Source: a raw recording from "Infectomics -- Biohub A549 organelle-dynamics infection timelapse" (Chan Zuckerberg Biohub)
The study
Live A549 human lung adenocarcinoma cells carrying fluorescent reporters are imaged in 3D over time on Mantis, a label-free and light-sheet microscope, with or without flavivirus. With this marker there are 16 Zika fields (well B4) and 4 uninfected fields (well A4). Fields of one well may overlap, so they are not independent replicates.

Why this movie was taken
It is one field of that collection, not chosen for what it shows. Cells in well B4 received Zika virus at MOI 5. Left, fluorescence: green is G3BP1, a cytosolic protein that gathers in stress granules; magenta is pAL17, a viral infection reporter. From general knowledge, not the record, such sensors are anchored in the endoplasmic reticulum and move into the nucleus when cut by the viral protease. Right, label-free phase of the same field, one plane. 67 frames, 30 min apart, 3 to 36 h after infection (if the archive's time marks the first frame); 0.227 µm per pixel. Fluorescence is a projection that may miss part of the cells' depth, at gamma 0.7; bright parts can saturate. Bleaching, drift and focus are uncorrected.

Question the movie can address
Do the distributions of G3BP1 and the reporter, and the cells' appearance, change over time after virus is added, and if so when and in which cells?

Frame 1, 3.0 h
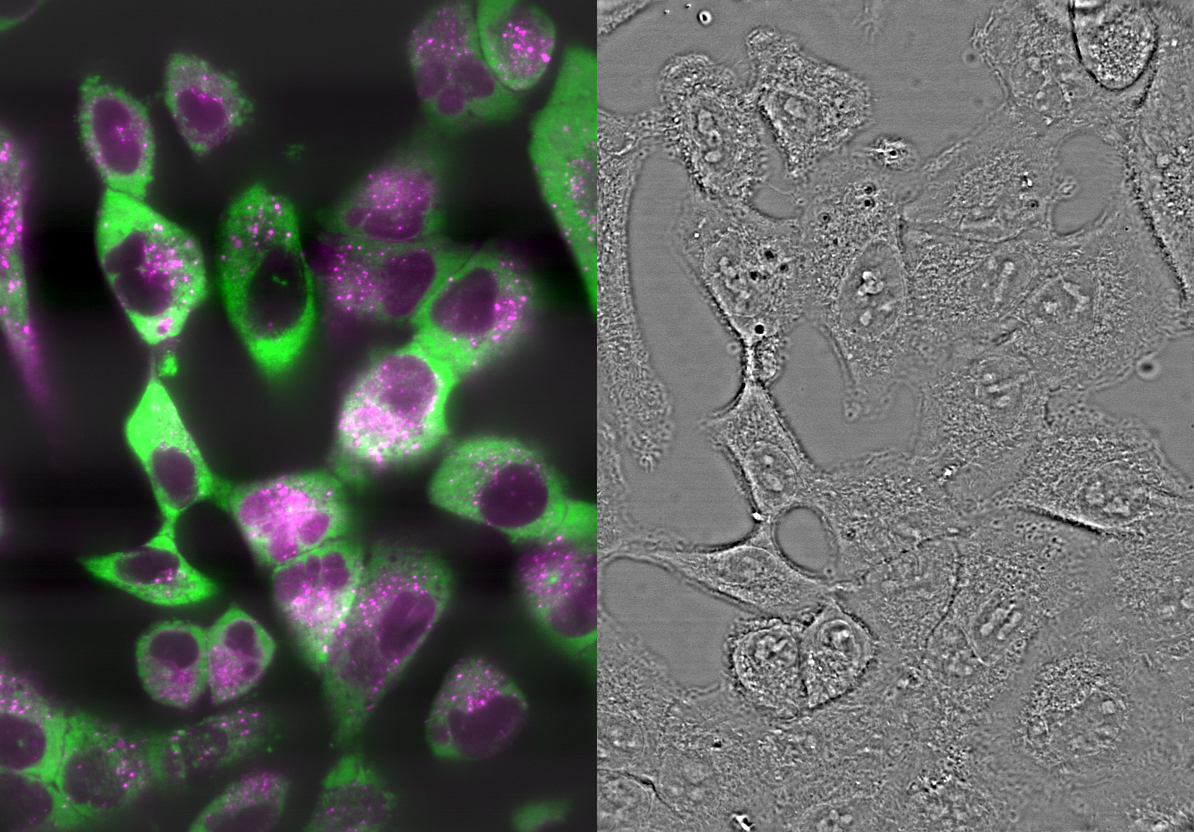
These A549 lung epithelial cells are in the first hours after Zika virus was added, and they still look like cells whose translation and reporter are undisturbed. G3BP1 is an RNA-binding protein that normally stays dispersed in the cytosol. When stress stalls translation, it condenses with untranslated mRNA into stress granules. Zika translates its polyprotein at the endoplasmic reticulum and remodels those membranes for replication. In other work, flaviviruses often limit stress-granule assembly, so infection need not produce granules. If pAL17 works like similar sensors, the viral protease will cut it from the ER and free it to enter the nucleus.

At 3 h, G3BP1 fills the cytoplasm smoothly and leaves the nuclei dark, with no clear granules; its level differs greatly between neighbours, probably from uneven expression. pAL17 lies mainly in a perinuclear haze and bright cytoplasmic puncta, perhaps reporter in lysosomes or aggregates. Nuclei are mostly dimmer than the surrounding reporter, so there is no convincing sign of cleavage; their faint signal may include out-of-focus light. Several nuclei are lobed, already at this early time. In phase, most cells are flat and spread with distinct nucleoli, and two small, rounded, adjoining cells may be recent daughters. Which cells are infected cannot yet be told.

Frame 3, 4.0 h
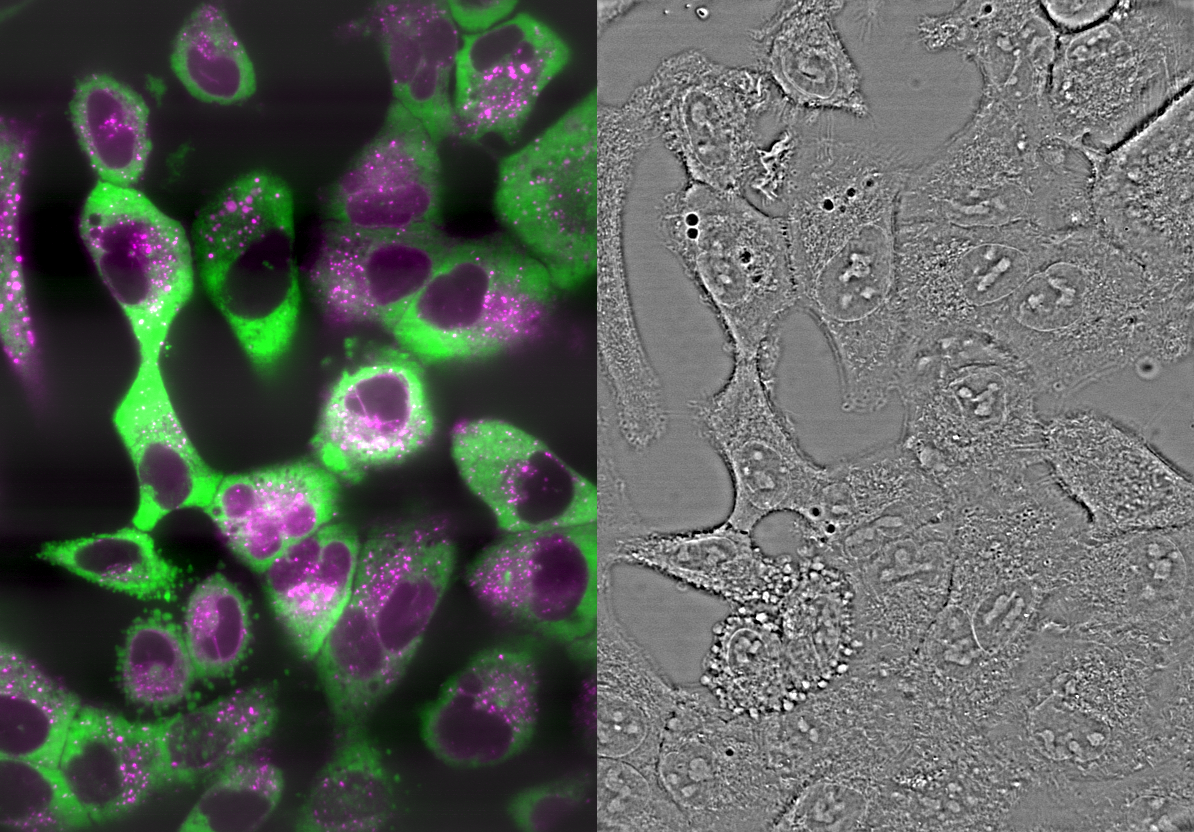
Blebbing now runs over the surfaces of the two small adjoining cells: a few protrusions at 3.5 h become a dense fringe around both by 4 h. The blebs hold G3BP1, so cytosol is being pushed into them, as happens when actomyosin contraction drives membrane off a weakened cortex. Both nuclei remain intact with visible nucleoli, so the cells may be recent daughters re-spreading, or stressed cells starting to die. Whether they flatten or shrink will decide. The narrow, pointed cell beside them, and a bright cell that has rounded up and pulled back from its neighbour, also show smaller blebs, so the behaviour is not limited to the pair.

G3BP1 otherwise stays diffuse. The few bright points in its cytoplasm mostly coincide with pAL17 puncta, so they are not clear stress granules. pAL17 still does not fill any nucleus; a line across the rounded cell's nucleus is probably a nuclear-envelope fold. Nothing yet ties the blebbing to Zika.

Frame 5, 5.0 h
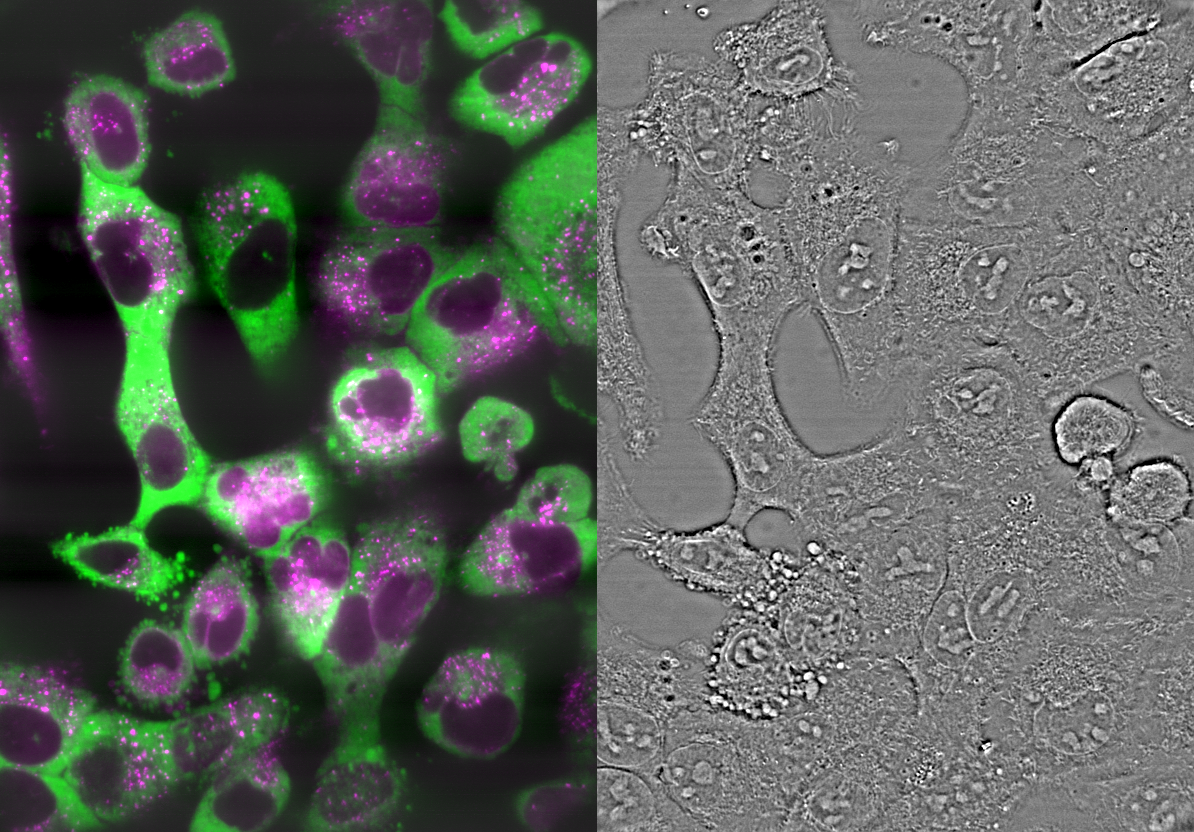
One cell near the cluster's edge passes through mitosis. At 4 h it was spread with an intact nucleus. By 4.5 h it has rounded up on retraction fibres, and its nuclear envelope has broken down: G3BP1 fills the cell except for a central band, the chromosomes lined up at metaphase. By 5 h cytokinesis has made two small, round daughters, with a lobed protrusion at the site where they separated, probably a bleb or part of the bridge. Irregular dark areas in the daughters are probably chromatin or re-forming nuclei. So at least this cell still completes division at 2 h or so past the first frame, whether infected or not, and G3BP1 stays diffuse throughout.

The blebbing pair has neither collapsed nor flattened, and both nuclei persist, so its fate is still open. The bright cell called rounded earlier has spread back toward its neighbour with fewer blebs, which argues against death. Elsewhere pAL17 remains mainly cytoplasmic, with no convincing nuclear entry and no clear stress granules.

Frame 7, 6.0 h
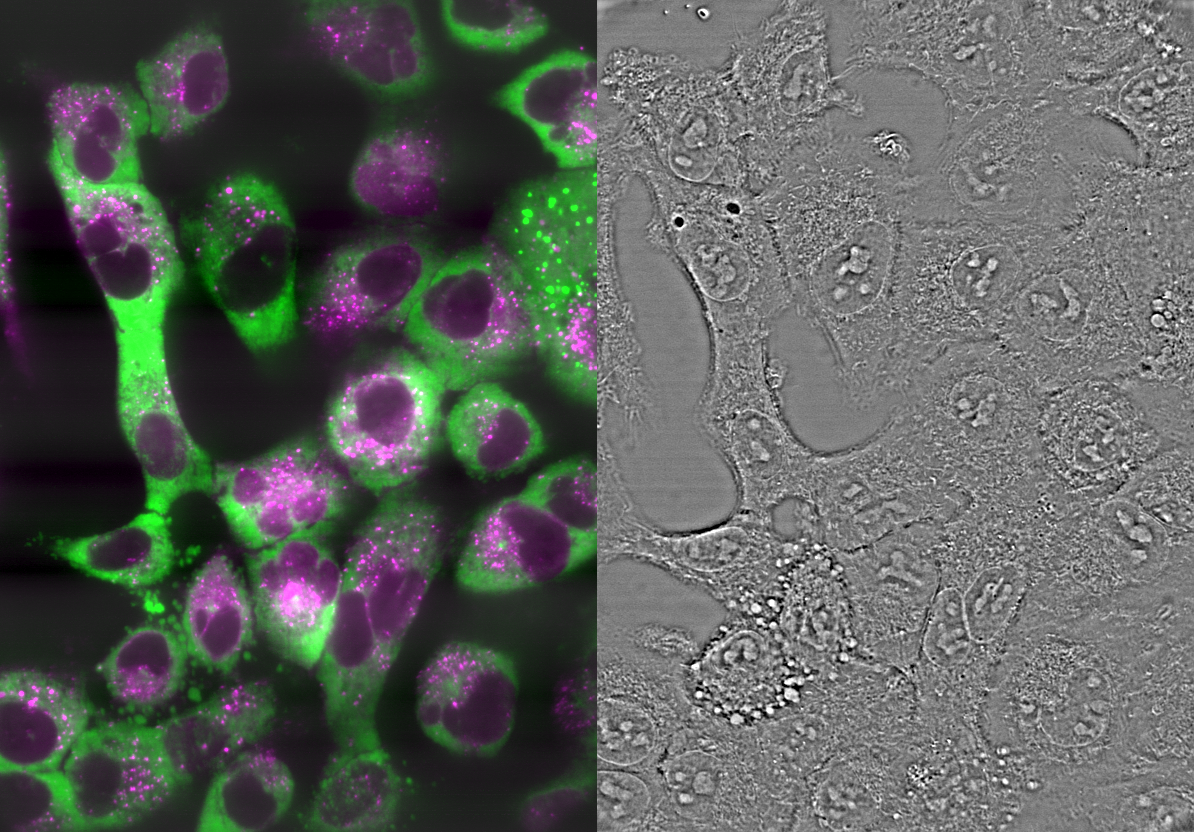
The first clear G3BP1 condensation happens in one cell, the large one at the edge of the field with abundant G3BP1. Its cytosol is smooth at 5 h, dotted with many small granules by 5.5 h, and holds fewer, larger ones by 6 h as its diffuse signal dims. Most granules lack pAL17, so these look like stress granules, nucleating within 30 min and then growing, probably by fusion. Translation has probably stalled there, perhaps because viral double-stranded RNA activated the kinase PKR. But pAL17 gives no clear nuclear signal to mark this cell as infected, and in other work high G3BP1 alone promotes condensation. Its neighbours stay diffuse, so this is not a field-wide response.

The mitotic daughters re-form G3BP1-excluding nuclei by 5.5 h and flatten by 6 h, completing a normal exit from division. The narrow pointed cell has lost most of its surface blebs, whereas the blebbing pair persists with intact nuclei, its fate still open.

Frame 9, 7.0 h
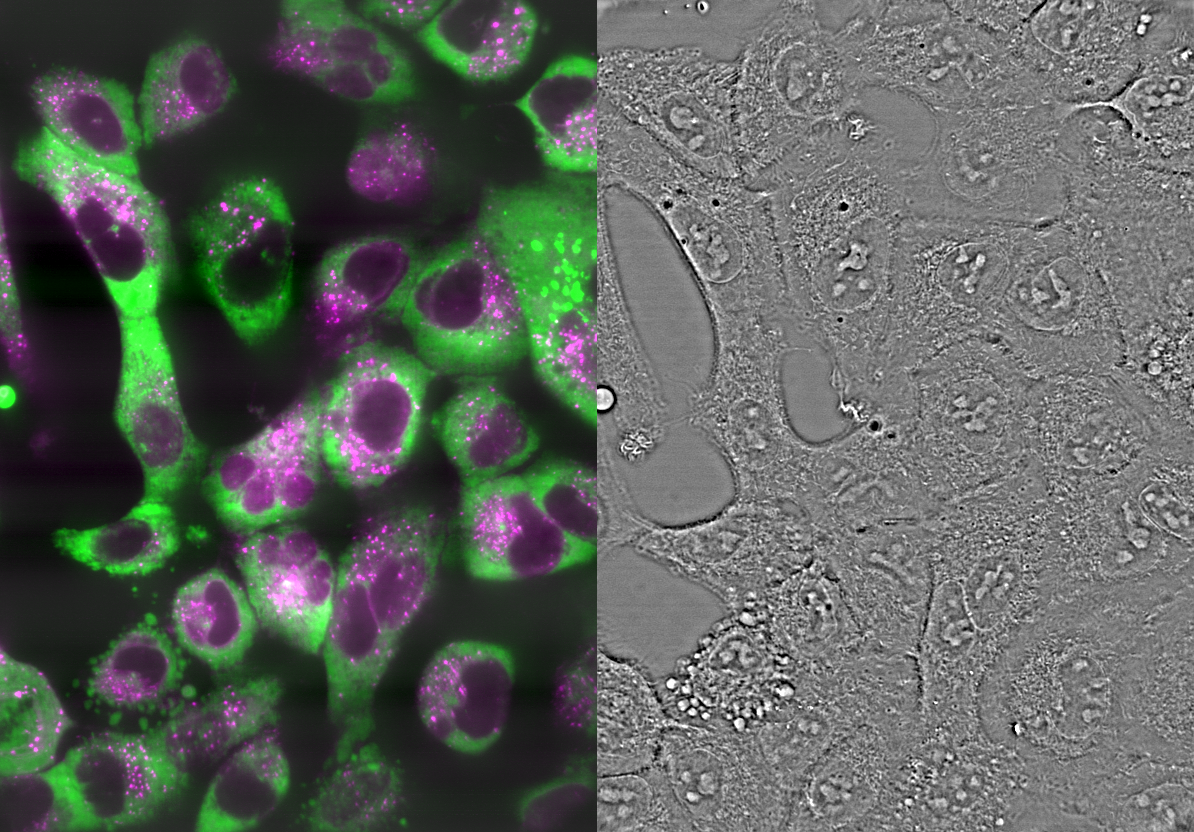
The stress-granule-bearing cell at the field edge is consolidating its granules, possibly with the response easing. At 6 h its G3BP1 granules are scattered; by 7 h fewer remain, as larger, irregular clumps near the pAL17 puncta, while the outer cytoplasm is smooth and its diffuse G3BP1 brighter. Granules probably fuse and are carried inward along microtubules. The brighter cytosol could mean G3BP1 is returning from them, but the cell's shifting position could also contribute. No other cell clearly forms granules.

One member of the blebbing pair has now lost most of its blebs and looks flatter, its nucleus intact, which favours recovery over death for that cell; its partner still blebs heavily. Another cell, at the opposite edge, has rounded up, and G3BP1 now occupies the area of its formerly dark nucleus. Its nuclear envelope has probably broken down for mitosis, so division continues. pAL17 still shows no convincing nuclear entry, so none of these behaviours can be assigned to infection.

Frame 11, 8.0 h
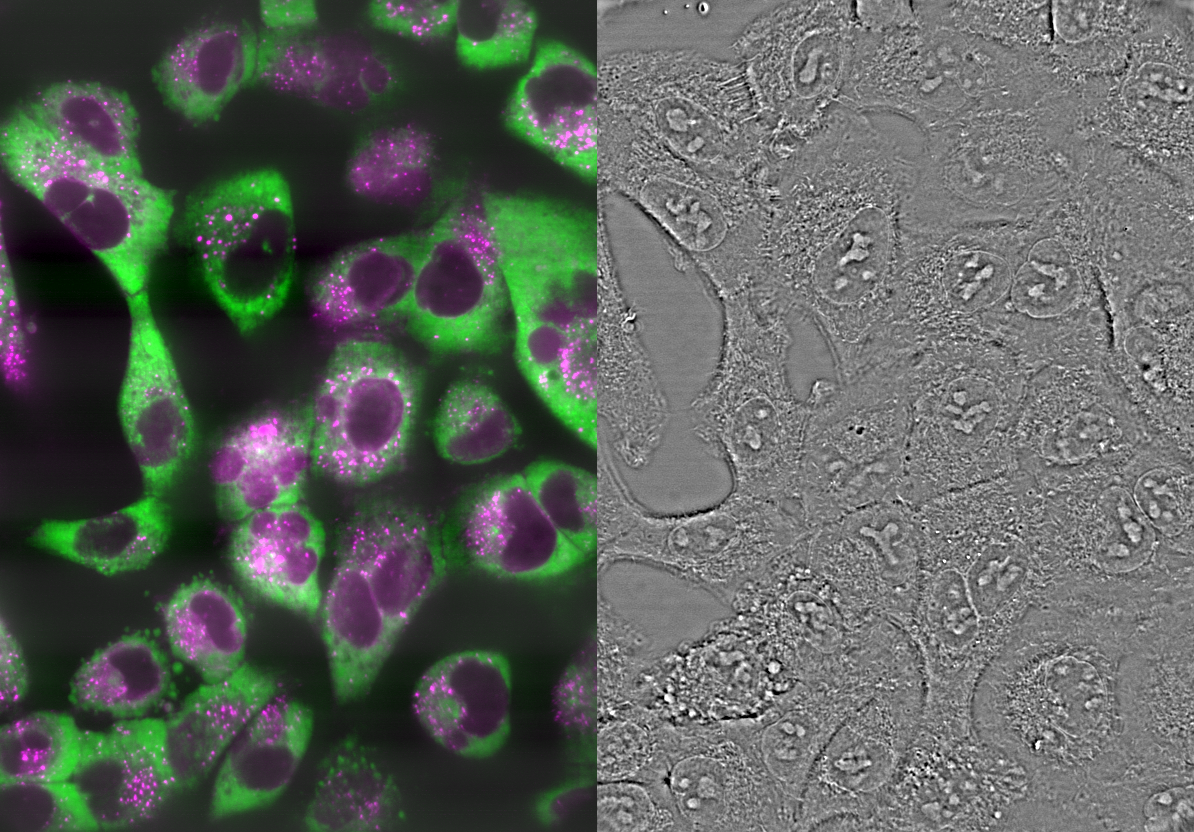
The one cell with clear G3BP1 granules, at the field edge, has dissolved them. The large clumps at 7 h are reduced to a few by 7.5 h, and by 8 h its cytosol is smooth and bright, so the recovery suggested earlier is now well supported. Loss of the clumps from a cytosol that is still visible argues for disassembly rather than movement out of view. Stress granules dissolve when translation restarts and mRNA leaves them, so the stress was probably transient, lasting about 2 h. In other work PKR activation can cycle on and off, but high G3BP1 or a brief stress unrelated to virus fits equally well.

The heavily blebbing cell now carries fewer, smaller blebs and is flatter, while its partner keeps a fine fringe; both nuclei remain intact, favouring recovery. The large rounded cell at the opposite edge has probably divided by 7.5 h: in its place is a much smaller round cell with compact dark chromatin, and a second G3BP1-filled body lies beside it, cut off by the edge. By 8 h the small cell is re-forming a G3BP1-poor nucleus, so it is leaving mitosis. pAL17 still shows no convincing nuclear entry.

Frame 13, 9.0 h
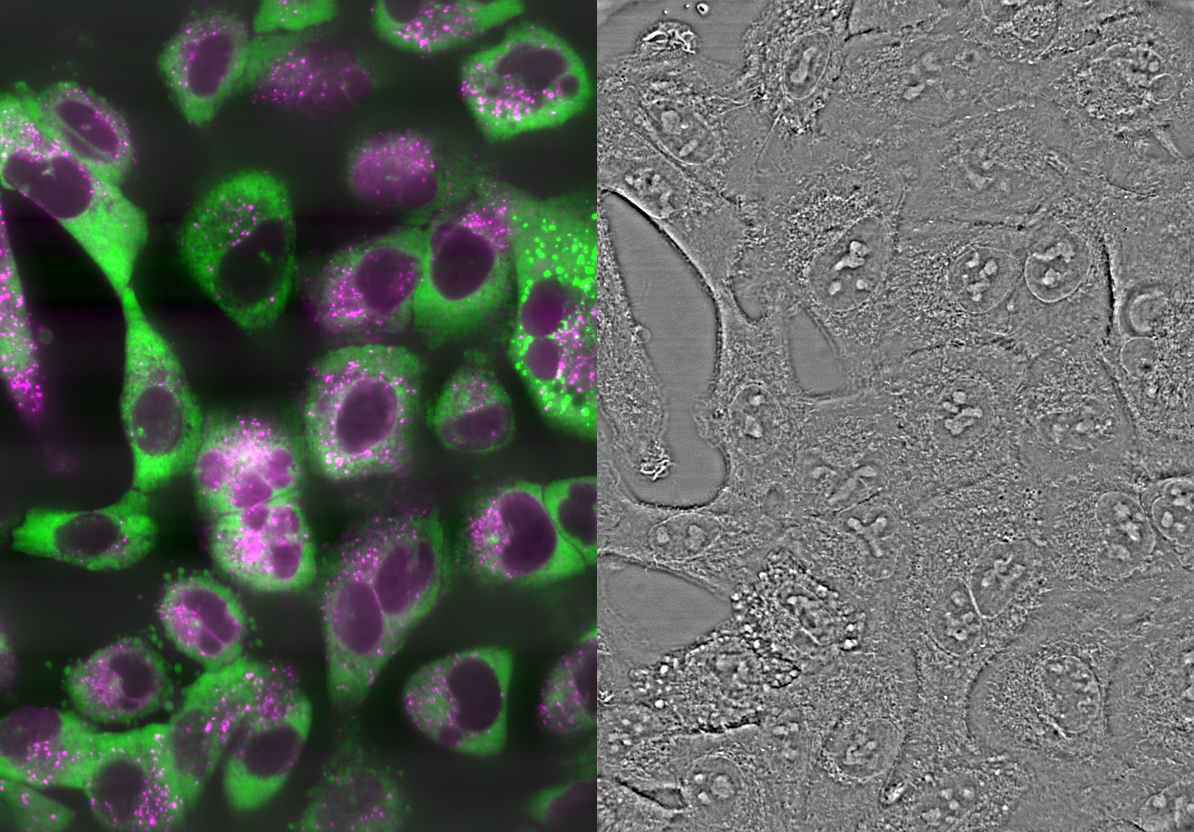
The field-edge cell that dissolved its G3BP1 granules condenses them again, in the same sequence as before. Its cytosol is smooth at 8 h, dotted with many small granules by 8.5 h, and by 9 h holds fewer, larger ones over a dimmer diffuse pool. The two onsets are about 3 h apart, so the cause did not simply end, as the single "transient stress" reading implied. In other work, PKR activation and its reversal by the phosphatase subunit GADD34 drive such cycles in virus-infected cells. That fits here, but pAL17 shows no clear nuclear entry in this cell, and high G3BP1 could lower its threshold. Its neighbours still keep G3BP1 diffuse.

The blebbing pair has not recovered as the last note suggested: blebs persist around both cells and are again dense around the upper, flatter one. Both nuclei remain intact, so death is not shown either.

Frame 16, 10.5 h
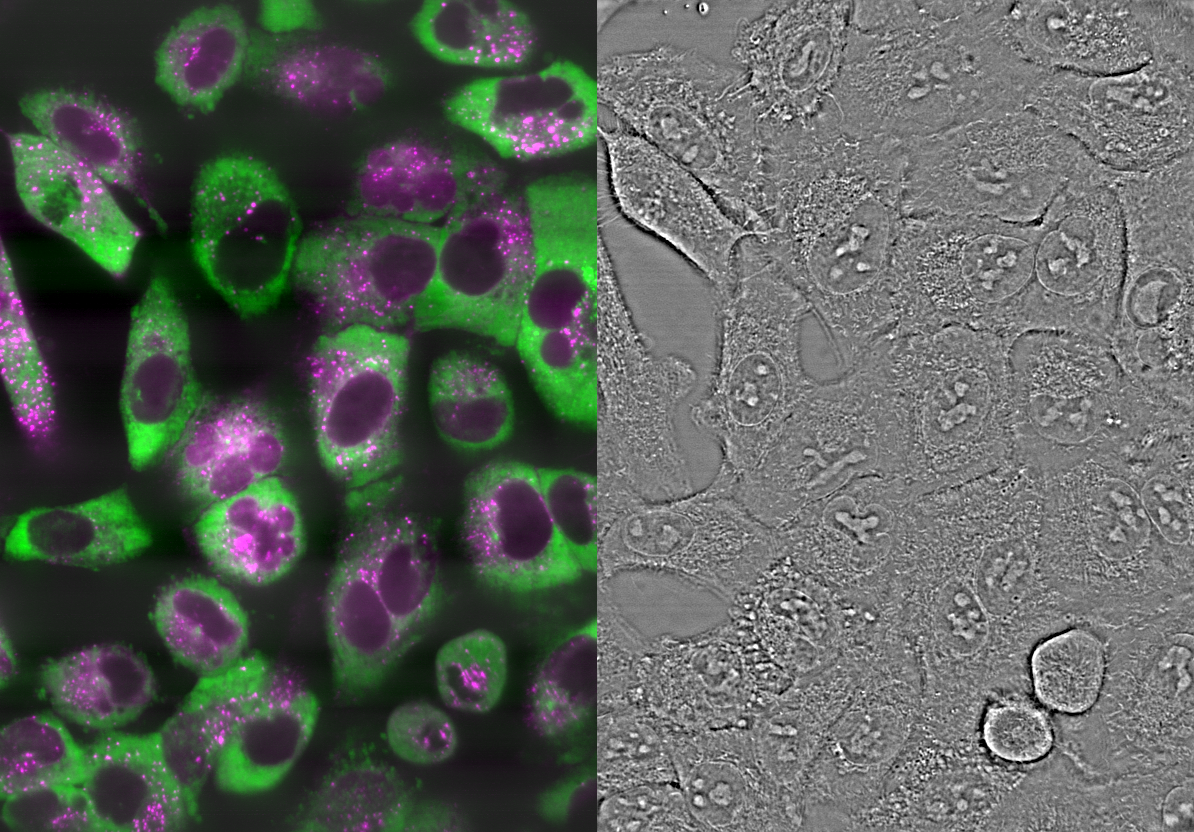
The field-edge cell dissolves most of its G3BP1 granules a second time, but not all of them. They thin from 9.5 to 10 h, and by 10.5 h the outer cytosol is smooth and bright while a cluster of bright granules still sits beside the nuclei. Two rounds of assembly, starting about 3 h apart and each followed by loss, point to repeated stalling and restart of translation. That strengthens the case for a feedback such as PKR opposed by GADD34, but the second recovery is incomplete, and pAL17 still does not enter this cell's nuclei, so a viral cause remains unproven.

Division also continues. A spread cell with an intact nucleus at 9.5 h has lost its envelope by 10 h, with G3BP1 surrounding an irregular dark patch, probably chromosomes. By 10.5 h it has become two round, refractile daughters. A second cell, which drew back its thinning contact with the elongated cell beside it, lets G3BP1 into its nuclear area by 10.5 h, so it is probably entering mitosis.

The blebbing pair carries fewer blebs by 10.5 h and keeps its nuclei; earlier relapses make recovery uncertain.

